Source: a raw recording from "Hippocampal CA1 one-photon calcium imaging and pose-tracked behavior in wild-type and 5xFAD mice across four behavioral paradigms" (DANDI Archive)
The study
The collection was made for asking how CA1 cells represent place, movement, objects and context across days, genotypes and drug treatments, in open fields and a contextual fear task. This is one recording of many, not chosen for what it shows.

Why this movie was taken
It samples day 1 of 4 in an arena (44 x 44 cm) with four fixed objects. The mouse is a freely moving wild-type C57BL/6J male, 6 months old; no drug is stated. Dorsal CA1 is filmed through a GRIN lens with a head-mounted miniscope; GCaMP6s brightens as calcium rises in active neurons. Left: fluorescence at fixed contrast. Right: local rise above each pixel's 30th percentile in the clip, diffuse background removed, black 0 to white +47.5%; field-wide changes show only on the left. The clip starts 390 s into the session and lasts 59.52 s: 169 frames, about 0.35 s apart, each averaging 7, so faster changes are blurred. Pixels are 2.33 µm. The video was motion-corrected by the authors and lossily compressed; bleaching is uncorrected. Scored visits: object 1, 0.0-1.2 s; object 2, 15.7-17.1, 37.8-40.5, 44.2-45.2 s; object 4, 22.8-23.7 s; object 3, 46.1-49.1 s. Rearing: 27.9-29.1, 33.6-34.8, 35.7-36.4, 52.7-53.4 s.

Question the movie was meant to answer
Which parts of the field change in fluorescence, when, and is there any relation to the mouse's position, movement, rearing or object visits?

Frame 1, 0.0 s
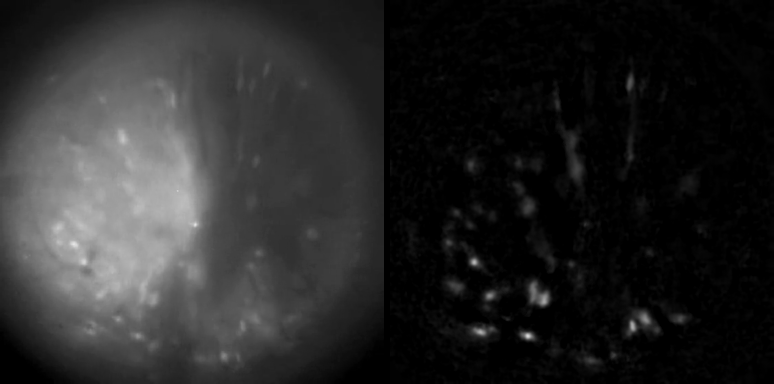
Dorsal CA1 is a sheet of densely packed pyramidal cells, with scattered interneurons, that combines entorhinal and CA3 input. When a pyramidal cell fires a burst, calcium enters through voltage-gated channels and GCaMP6s brightens, then fades over a second or so, so each flash outlasts the spikes behind it. In other work, many CA1 pyramidal cells fire mainly in one part of an arena, and some also respond to objects or to running speed; at any moment only a small fraction is active. This recording asks whether such selectivity shows as the mouse moves among four objects on its first day with them.

As the clip opens, the mouse is at object 1 and activity is already sparse and distributed: about a dozen compact, roughly soma-sized patches stand above their own baseline, most in the brighter tissue and along its adjoining margin, with another cluster in the dimmer part. Their neighbours remain near baseline. Longer streaks also carry signal and are probably processes or cells viewed obliquely, though out-of-focus tissue could contribute. The bright-dim divide probably reflects expression, depth or overlying tissue rather than activity, since it largely vanishes after background removal. One frame cannot tie any cell to object 1.

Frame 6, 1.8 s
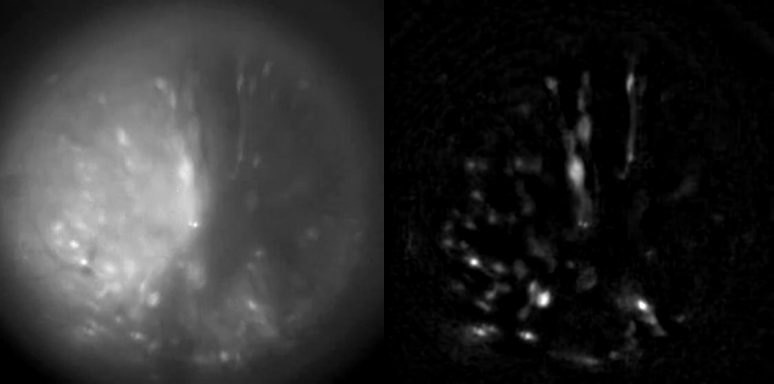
Different CA1 cells are gaining and losing calcium on their own schedules as the mouse finishes at object 1 and leaves. Along the bright-dim margin, a spindle-shaped body with tapering ends rises within about 0.4 s, together with fainter neighbours, and is still elevated at 1.8 s. Sustained or repeated firing probably keeps it up, helped by GCaMP6s's slow decay. Its shape strengthens the earlier idea that some streaks are cells and processes seen obliquely, although the joint rise could include a slight focus shift.

Farther down in the brighter tissue, one of two touching patches brightens to about 1.1-1.4 s and then eases, while its partner changes little, so adjacent cells are not simply driven together. In the dimmer part, the initially active pair fades and a compact neighbour lights abruptly at 1.8 s, after the visit ended. The margin signal outlasts the visit too, so one departure cannot separate object, place and movement.

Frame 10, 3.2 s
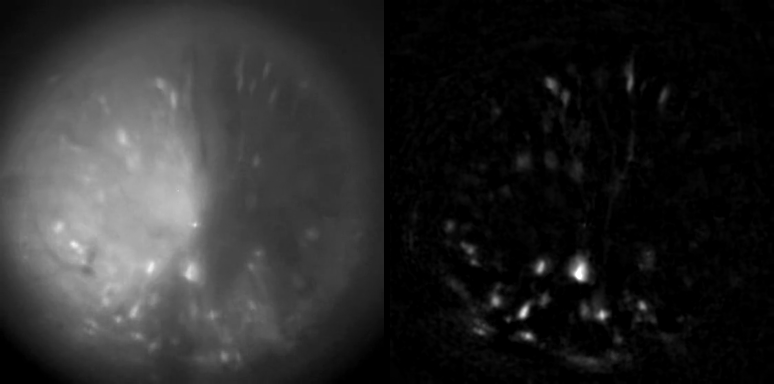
CA1 activity passes to a new set of cells in the two seconds after the mouse leaves object 1. In the lower field, an elongated body beside an already bright patch lights at 2.1 s. A large patch at the foot of the bright-dim margin jumps at 2.5 s, as a compact cell in the dimmer part, faint at 2.1 s, reaches full strength. Another cell in the bright tissue joins at 2.8 s. Each rises within one or two frames, and the large patch is still high at 3.2 s, as expected when a burst loads calcium quickly and GCaMP6s lets go slowly. Its soft halo probably comes from scattered light or overlapping cells.

The spindle-shaped cell meanwhile fades over about a second, as does the dim-side cell that lit at 1.8 s. The spindle's neighbours fade with it, so a focus shift there remains possible. The staggered onsets lower down argue against one shared cause. Such succession could reflect place cells firing along a path, but no visit or rear is scored here and a single pass cannot show it.

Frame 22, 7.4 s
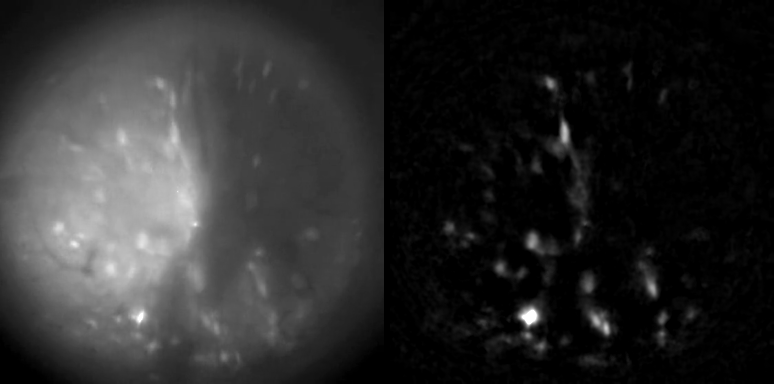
CA1 activity keeps changing hands with no visit or rear scored, so these bursts need no object contact. The large patch at the foot of the margin is gone by 4.6 s. The compact dim-side cell, easing at 3.2 s, fires again to a second peak at 3.9-4.3 s and loses about half of that signal by 6.0 s. At 4.3-4.6 s two bodies in the bright tissue near the margin's foot light together and stay up for about two seconds. Above them a club-shaped body lights with a thin tail, and both remain raised to 6.0 s. This is probably a soma and dendrite of one pyramidal cell seen obliquely, with backpropagating spikes opening dendritic calcium channels.

At 6.0 s a cell touching the elongated body in the lower field flares. It is strongest around 6.7 s and still bright at 7.4 s, suggesting a strong or repeated burst, while its neighbour shows no matching surge. A margin spindle and several dim-side cells have joined by 7.4 s. The spindle's onset beside the fading club could be a handover between cells, but a slight focus or tissue shift could contribute.

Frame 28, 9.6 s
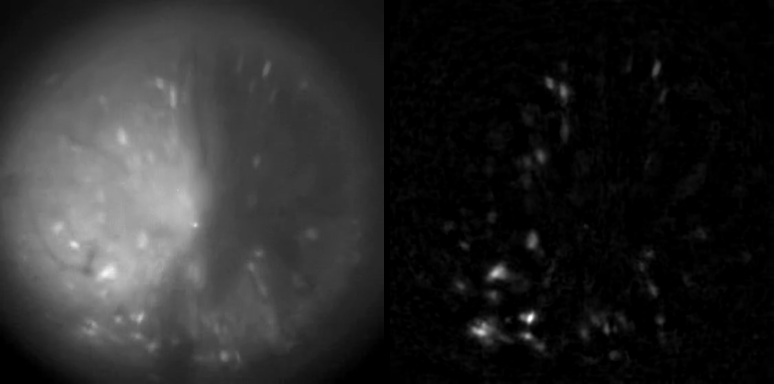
Activity moves between CA1 cells again with no visit or rear scored, and this time several cells decline together while a few rise. At 7.8 s a compact cell near the foot of the bright tissue jumps within about two frames, along with an irregular patch against it. The patch has mostly faded by 9.2 s, while the cell fades more slowly. They could be a soma and its out-of-focus dendrites, or overlapping neighbours. The dim-side cells strengthen briefly near 7.8 s and are much weaker by 9.6 s, as expected when firing stops and calcium is cleared. The strong lower cell dims but stays raised, so its burst was large or firing continued.

Meanwhile a cluster at the lower edge of the bright tissue builds from about 9 s, a cell above it surges at 9.6 s, and a slender dim-side cell near the top gains signal. These opposite changes argue against a uniform brightness shift. The tissue background keeps its position and fine detail throughout, so the joint fading probably reflects calcium clearance rather than movement.

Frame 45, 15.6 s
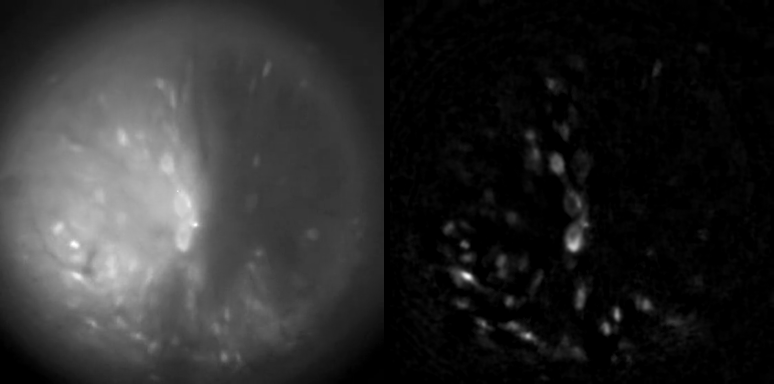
CA1 activity first continues as separate cell bursts, then shifts to a group along the bright-dim margin. At 10.6 s a compact cell low in the dim part is bright and fading by 11.7 s, as in earlier single-cell transients. Fluorescence across the whole field then rises by about a tenth between 11.3 and 12.4 s, as the mouse reaches the wall. By 12.8 s several structures along the margin appear together: a tailed spindle, a ring-like body, a larger cup-shaped one and a streak below.

Joint firing of a group of cells, with GCaMP excluded from the nuclei, could give rings. The cup measures about 41 by 29 µm, against 20-27 µm for the compact somata, so overlapping cells are possible. The tissue background keeps its position and fine detail as the group lights, so displacement is unlikely to have produced it. A small loss of detail from about 14.9 s means focus could add to the later rearrangement.

Some cells elsewhere keep their own schedules: one low in the bright tissue peaks at 13.1 s, an elongated neighbour at 14.5 s and another with a tail at 15.6 s. The margin group precedes the object 2 visit by about three seconds, so contact did not trigger it, though approach or place could contribute.

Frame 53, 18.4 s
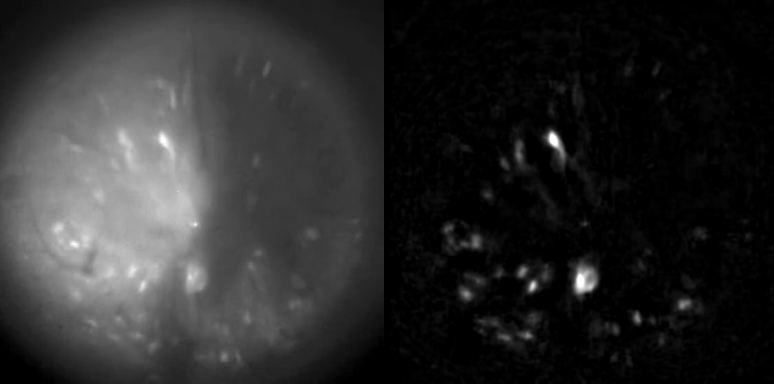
CA1 activity passes from the margin group to separate cells while the mouse is at object 2 and just after it leaves. The cup-shaped body dims sharply between 15.9 and 16.7 s, and its ring-like and oval neighbours fade by about 17.4 s. They lose signal largely in place, which fits calcium clearance.

A compact cell in the lower dim part begins to brighten at 15.9 s, within the visit, and peaks at 17.4 s. It could respond to the object, the place or slowing there; the later object 2 visits can test this. A cell low in the bright tissue starts in the last moments of contact at 17.0 s and peaks at 17.4-17.7 s, and its neighbour is brightest at 18.1 s, as if firing passed between them.

A tailed body, probably a soma and process, then lights near the upper margin. By 18.4 s a broad round body with a brighter core surges below the margin's foot, perhaps overlapping cells. Other fine structures change around 18.1 s, so a slight focus shift may contribute.

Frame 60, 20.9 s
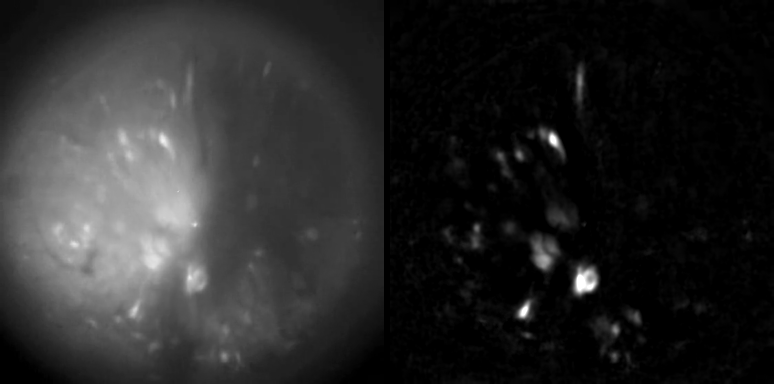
CA1 recruits another neighbouring group, now around the margin's foot, while the mouse is between objects 2 and 4 with no visit or rear scored. The broad round body there resolves into a ring and an adjoining core. The core dims by 19.8 s and flares again at 20.2-20.9 s while the ring persists, which supports overlapping cells. The core's second rise implies renewed firing, and the ring's dark centre fits GCaMP excluded from a nucleus.

A patch just above appears at 18.8 s and fades by about 20.2 s. In the adjoining bright tissue, one body lights at 19.1 s, a second above it by 19.8 s and probably a third by 20.9 s. An elongated cell farther down jumps at 19.1 s and, like the tailed body near the upper margin, stays high, suggesting continued firing.

Clusters at the lower edge and on the dim side fade meanwhile. The staggered onsets favour separate firing, but the soft, broad bodies and loss of fine detail could partly reflect a focus shift.

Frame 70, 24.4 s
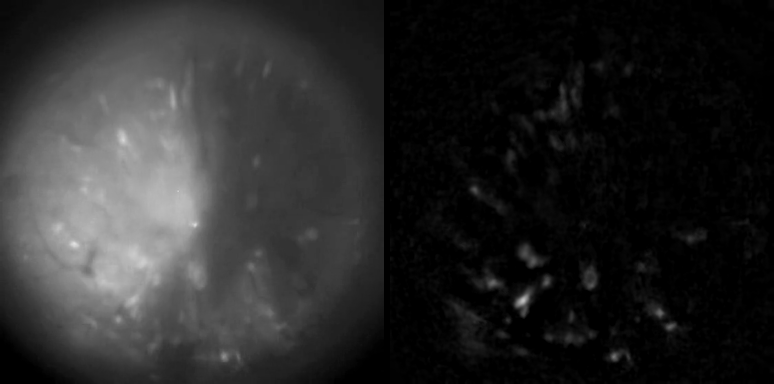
The recently recruited CA1 group winds down as the mouse reaches object 4, leaving fewer strongly active cells during the visit. The core beside the ring weakens from 21.6 s and is nearly gone by 23.4 s, while the ring fades more slowly and is still visible at 24.4 s. Their different decays further support two overlapping cells. The tailed body near the upper margin and the bodies in the bright tissue also decline, as expected when firing stops and calcium is cleared. This decline starts before the visit, so contact did not trigger it.

A compact cell beside the fading bright-tissue bodies flares at 22.3 s, half a second before scored contact, and falls to about a third by 23.4 s. A cell low on the dim side peaks at 22.7 s and fades over the same second. These brief transients fit short bursts, and the tissue background stays sharp, so no focus shift is needed to explain them. In the last moments of the visit, a body touching the elongated lower cell brightens at 23.7 s and remains raised at 24.4 s; one visit cannot separate object from place.

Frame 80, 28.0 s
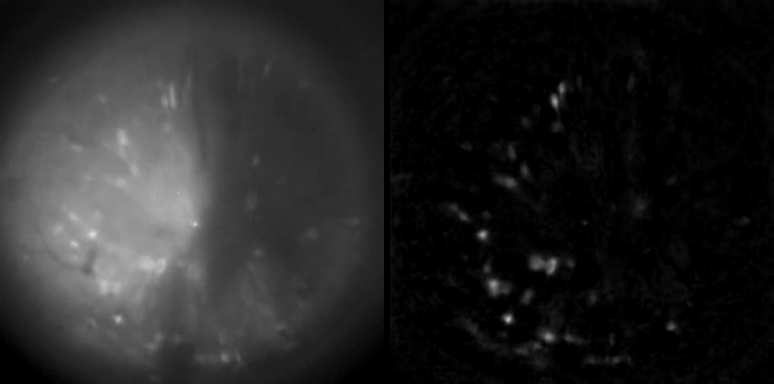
CA1 recruits a new set of cells after the mouse leaves object 4, and then the whole field dims as the mouse slows to about 2 cm/s. Low in the bright tissue, one compact cell jumps at 24.8-25.2 s and another higher up at 25.5 s, as a third, already faintly raised, strengthens between them. All three fade only gradually to 28.0 s, fitting strong bursts followed by slow GCaMP6s decay, perhaps with some continued firing. Their staggered onsets favour separate firing. The ring below the margin's foot is gone by 25.9 s, when a tapered cell lights below it; that cell has nearly faded by 28.0 s. Nearby in the bright tissue, a round body builds from 26.2 s and its neighbour is brightest at 28.0 s, too close to rear onset to attribute to rearing.

Fluorescence in bright and dim tissue alike falls by about a tenth between 25.9 and 28.0 s, mostly before the rear scored at 27.9 s, so rearing did not start it. Weaker activity in the dense neuropil could cause this, since slowing reduces drive to CA1, but blood volume, illumination or focus could contribute.

Along the upper margin, a broad tailed body gives way to a brighter tip, and many small bodies sharpen together by 26.9 s. Focus may contribute there, so not all of these are new bursts.

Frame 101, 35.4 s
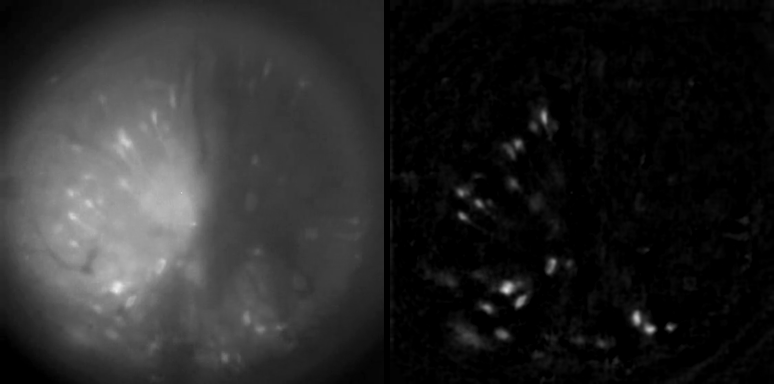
CA1 holds an unusually stable pattern through the first rear while the mouse barely moves (about 3 cm/s), then recruits new cells during the second (33.6-34.8 s). The field-wide dimming bottoms out at 29.4-30.1 s, about 15% below usual, and recovers by 33.3 s, before the second rear. No strong new group appears by 29.1 s, and patterns four seconds apart remain far more alike than in the rest of the clip. The pair near the margin's foot persists beyond 30.5 s, probably through continued firing. A lower bright-tissue cell, faded by 29.8 s, fires again at 30.1-30.5 s. A long, thin dim-side structure is raised at 30.5-31.9 s, probably a soma and its process.

An elongated cell low in the bright tissue flares intensely at 33.7 s, as the second rear begins, and is dimmer by 35.4 s. It did not flare during the first rear and was raised near object 4, so rearing alone does not explain it. A dim-side cell follows at 34.4 s and several tailed cells higher up at 34.7 s, all within the rear; more lower cells light by 35.4 s. Staggered onsets favour separate firing, but fine tissue detail is about 10% weaker than usual from 32 s onward, so head movement probably shifted the focus too.

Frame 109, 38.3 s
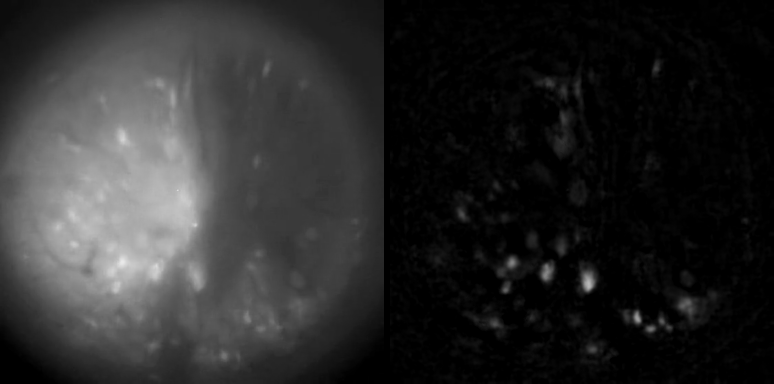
CA1 carries the set recruited in the second rear through the third, brief one (35.7-36.4 s), then exchanges it for another before the mouse reaches object 2. Two neighbouring dim-side cells peak in turn: one, lit at 35.4 s, peaks at 35.8 s, and the other, fading since the second rear, fires again at 36.5-36.8 s as the third rear ends. This favours separate firing over a shared focus change. Both were raised before the third rear, so it did not start their activity. The second cell's two peaks fall in and just after rears, but it was silent in the first.

From 36.8 to 37.9 s the tailed cells in the bright tissue fade as broad, faint ovals emerge along the margin. Fine tissue detail, weak through the second and third rears, returns within the same half second, so the focal plane probably moved, perhaps as the head came down. Firing probably contributes at the margin's foot: one cell brightens at 37.2 s, while beside it a streak becomes a broad body and then a bright core by 38.3 s.

These changes begin before scored contact at 37.8 s, so touch did not trigger them. Margin bodies also preceded the first object 2 visit, so approach, place or a repeated head posture could be involved.

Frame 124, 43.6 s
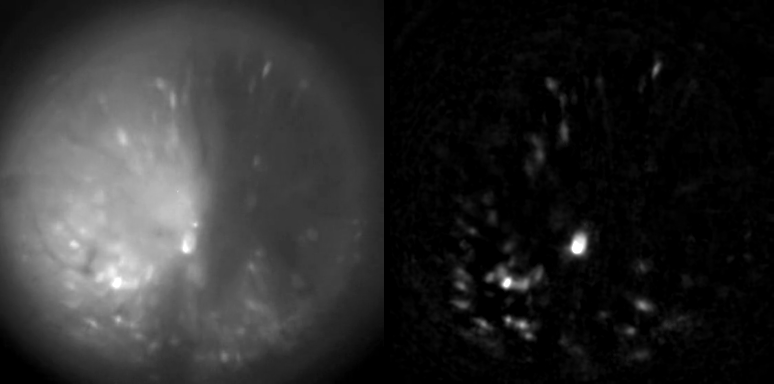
CA1 shifts activity among small cell groups during the second object 2 visit, and the turnover continues after contact ends at 40.5 s. By 39.0 s the cells at the margin's foot have dimmed, while a lower bright-tissue cell and two compact dim-side cells flare. The bright-tissue cell lights at 38.3-38.6 s, stays strong to 40.7 s and fades from 41.1 s, so it spans most of this visit, although it was silent in the first. The two dim-side flares come from different cells than the first visit's; that earlier cell rises only weakly at 38.3-38.6 s.

With contact over, a bright-tissue cell below the margin's foot, beside the one that faded after 38.3 s, flares at 40.7 s. Cells lower down and on the dim side follow by 41.8 s, then fade gradually. The soft margin ovals seen at 40.0 s could be partly focus.

A large cell just above the margin's foot appears at 43.2 s, as the mouse reaches the wall, and is intensely bright by 43.6 s, probably from a strong burst. It lies where the cup-shaped body lit within about a second of an earlier arrival at the wall, also before object 2. Place or approach could therefore contribute, but touch did not start it.

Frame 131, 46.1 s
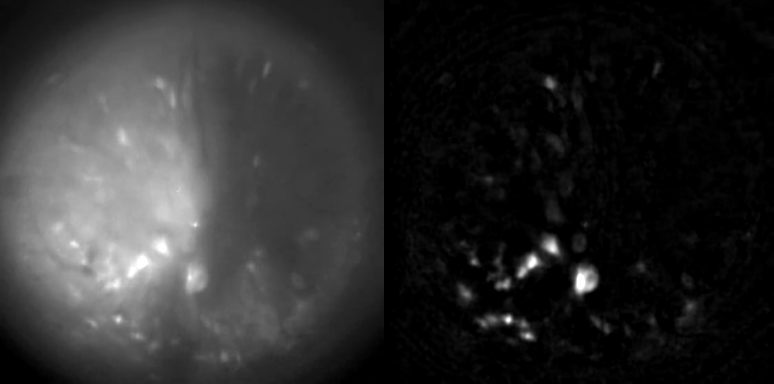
CA1 lets one burst decay through the third object 2 visit, then recruits another group around the margin's foot as the mouse leaves. The large cell peaks before contact and fades in place from 43.9 s, leaving a faint ring by 45.3-46.1 s. This fits calcium clearance from a soma whose nucleus excludes GCaMP. The compact dim-side cells also fade, with no clear new flare there, weakening the idea that they respond reliably to object 2.

In the bright tissue, one body fires during the last of the contact (45.0-45.3 s), and others nearer the margin light at 46.1 s. Below the margin's foot, a ring with a brighter side core appears at 45.7 s, after contact, and strengthens by 46.1 s, just as object 3 contact begins. Its shape and position match the ring and core active after the first visit almost exactly, so the same cells have fired again.

The order matches too. On both wall-side approaches to object 2 the large margin cell fired first, this same bright-tissue body near the end of contact, and the ring and core as the mouse re-entered the centre. Reactivation of one sequence by place or route is likelier than chance overlap, but two passes are few, and a repeated head posture could contribute.

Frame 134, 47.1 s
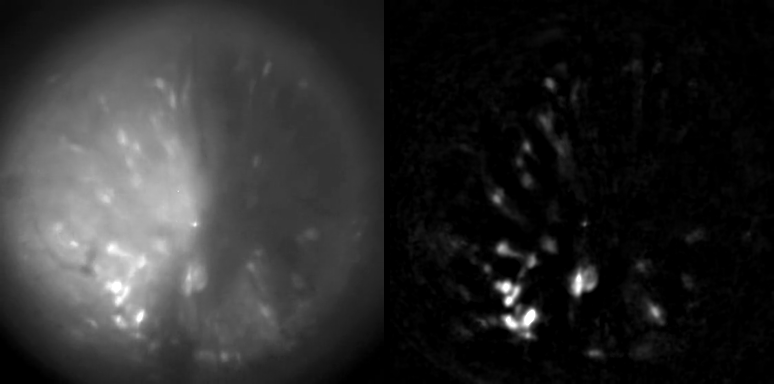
CA1 recruits a strong lower-field group as the mouse begins its object 3 visit, while the bright-tissue pair near the margin's foot declines. An elongated cell low in the bright tissue flares by 46.4 s with two compact cells above it, and all three are still strong at 47.1 s. A tailed body higher up, probably a soma and process, follows at 46.8 s. A dim-side cell and a body beside the elongated cell brighten at 47.1 s. These staggered onsets favour separate bursts. The first come within one frame of scored contact, so contact or arrival at that place could contribute; the mouse still averages 9 cm/s at 46-48 s, so slowing is a weaker explanation. The elongated cell is also the one that burst strongly from 6.0 s, away from any object, so it is not specific to object 3.

The core beside the ring dims to 46.8 s and rebrightens as a narrower streak at 47.1 s while the ring persists, again consistent with two overlapping cells and renewed firing in one. However, tapered bodies sharpen higher in the bright tissue as soft ovals weaken, so a focus shift probably adds to the turnover and may have reshaped the core.

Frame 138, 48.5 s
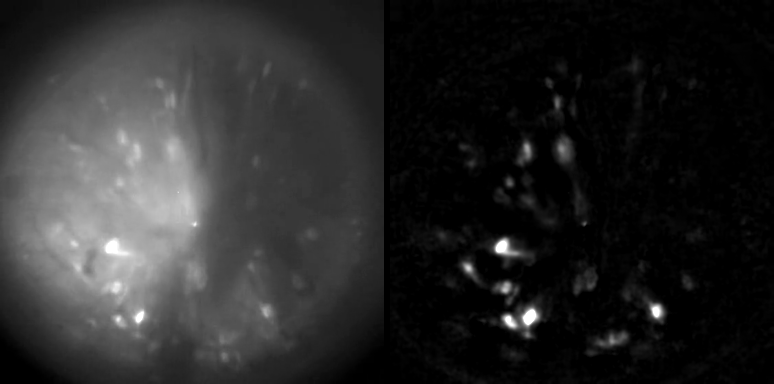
CA1 keeps replacing its active cells while the mouse stays at object 3, so the visit does not hold one fixed ensemble on. The dim-side cell jumps to full strength at 47.5 s with a fan-like haze toward the margin's foot, probably its processes, and stays high to 48.5 s. The tailed body in the bright tissue weakens until 47.8 s, then surges at 48.2-48.5 s in both soma and tail. This implies a fresh burst, probably with backpropagating spikes loading its dendrite. A smaller tailed neighbour builds from 47.8 s.

The elongated lower cell remains strong throughout, suggesting continued firing, while the two compact cells above it fade. The core beside the ring dims faster than the ring, and both are faint by 48.5 s, largely in place, as expected from calcium clearance.

These staggered, opposite changes favour separate firing, though the soft oval and streak emerging along the margin could be partly focus. The dim-side cell lies where one flared during the second object 2 visit and is probably the same cell, so its response is not specific to object 3.

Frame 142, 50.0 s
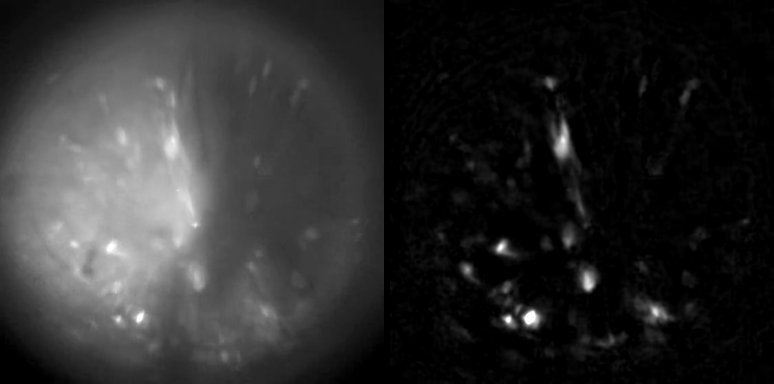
CA1 hands activity from the object 3 group to cells around the margin's foot as the mouse leaves. The tailed bright-tissue cell dims in soma and tail together from about 49.6 s, and the dim-side cell weakens by 50.0 s, both in place, as expected when firing stops and calcium is cleared. The elongated lower cell stays strong, so at least some of the visit's activity outlasts contact.

Where the ring and core had faded, a compact body reappears at 49.2 s, just after contact ended, and peaks near 49.6 s. This is probably renewed firing in one of those overlapping cells. It also weakens any tie to leaving object 2 specifically.

Along the margin, a soft oval gives way between 49.2 and 50.0 s to a bright spindle with fine processes, while upper bright-tissue bodies fade together. The spindle brightens steeply while the tissue background keeps its fine detail, so a burst in a soma and its processes probably drives this, though a small focus change could add to it. Another body lights just above the margin's foot at 50.0 s.

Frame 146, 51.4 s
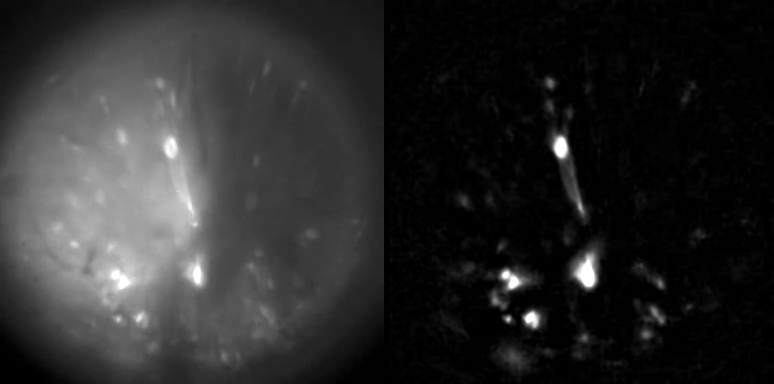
CA1 fires a fresh round of separate bursts with no visit or rear scored, more than a second before the next rear. Below the margin's foot, the compact body that reappeared after object 3 dims to 50.7 s, then flares at 51.0 s with a haze fanning upward and stays strong at 51.4 s. A burst probably loads calcium into a soma and its processes, perhaps with an overlapping neighbour. Two touching cells low in the bright tissue follow, faint or partial at 51.0 s and intense by 51.4 s.

The margin spindle becomes a compact oval with a long tapering tail by 50.7 s, and both persist in place to 51.4 s, as expected of a strong burst in a soma and dendrite, though focus may have sharpened it.

The tailed bright-tissue cell and the dim-side cell keep fading, while the elongated lower cell stays bright and only begins to ease by 51.4 s.

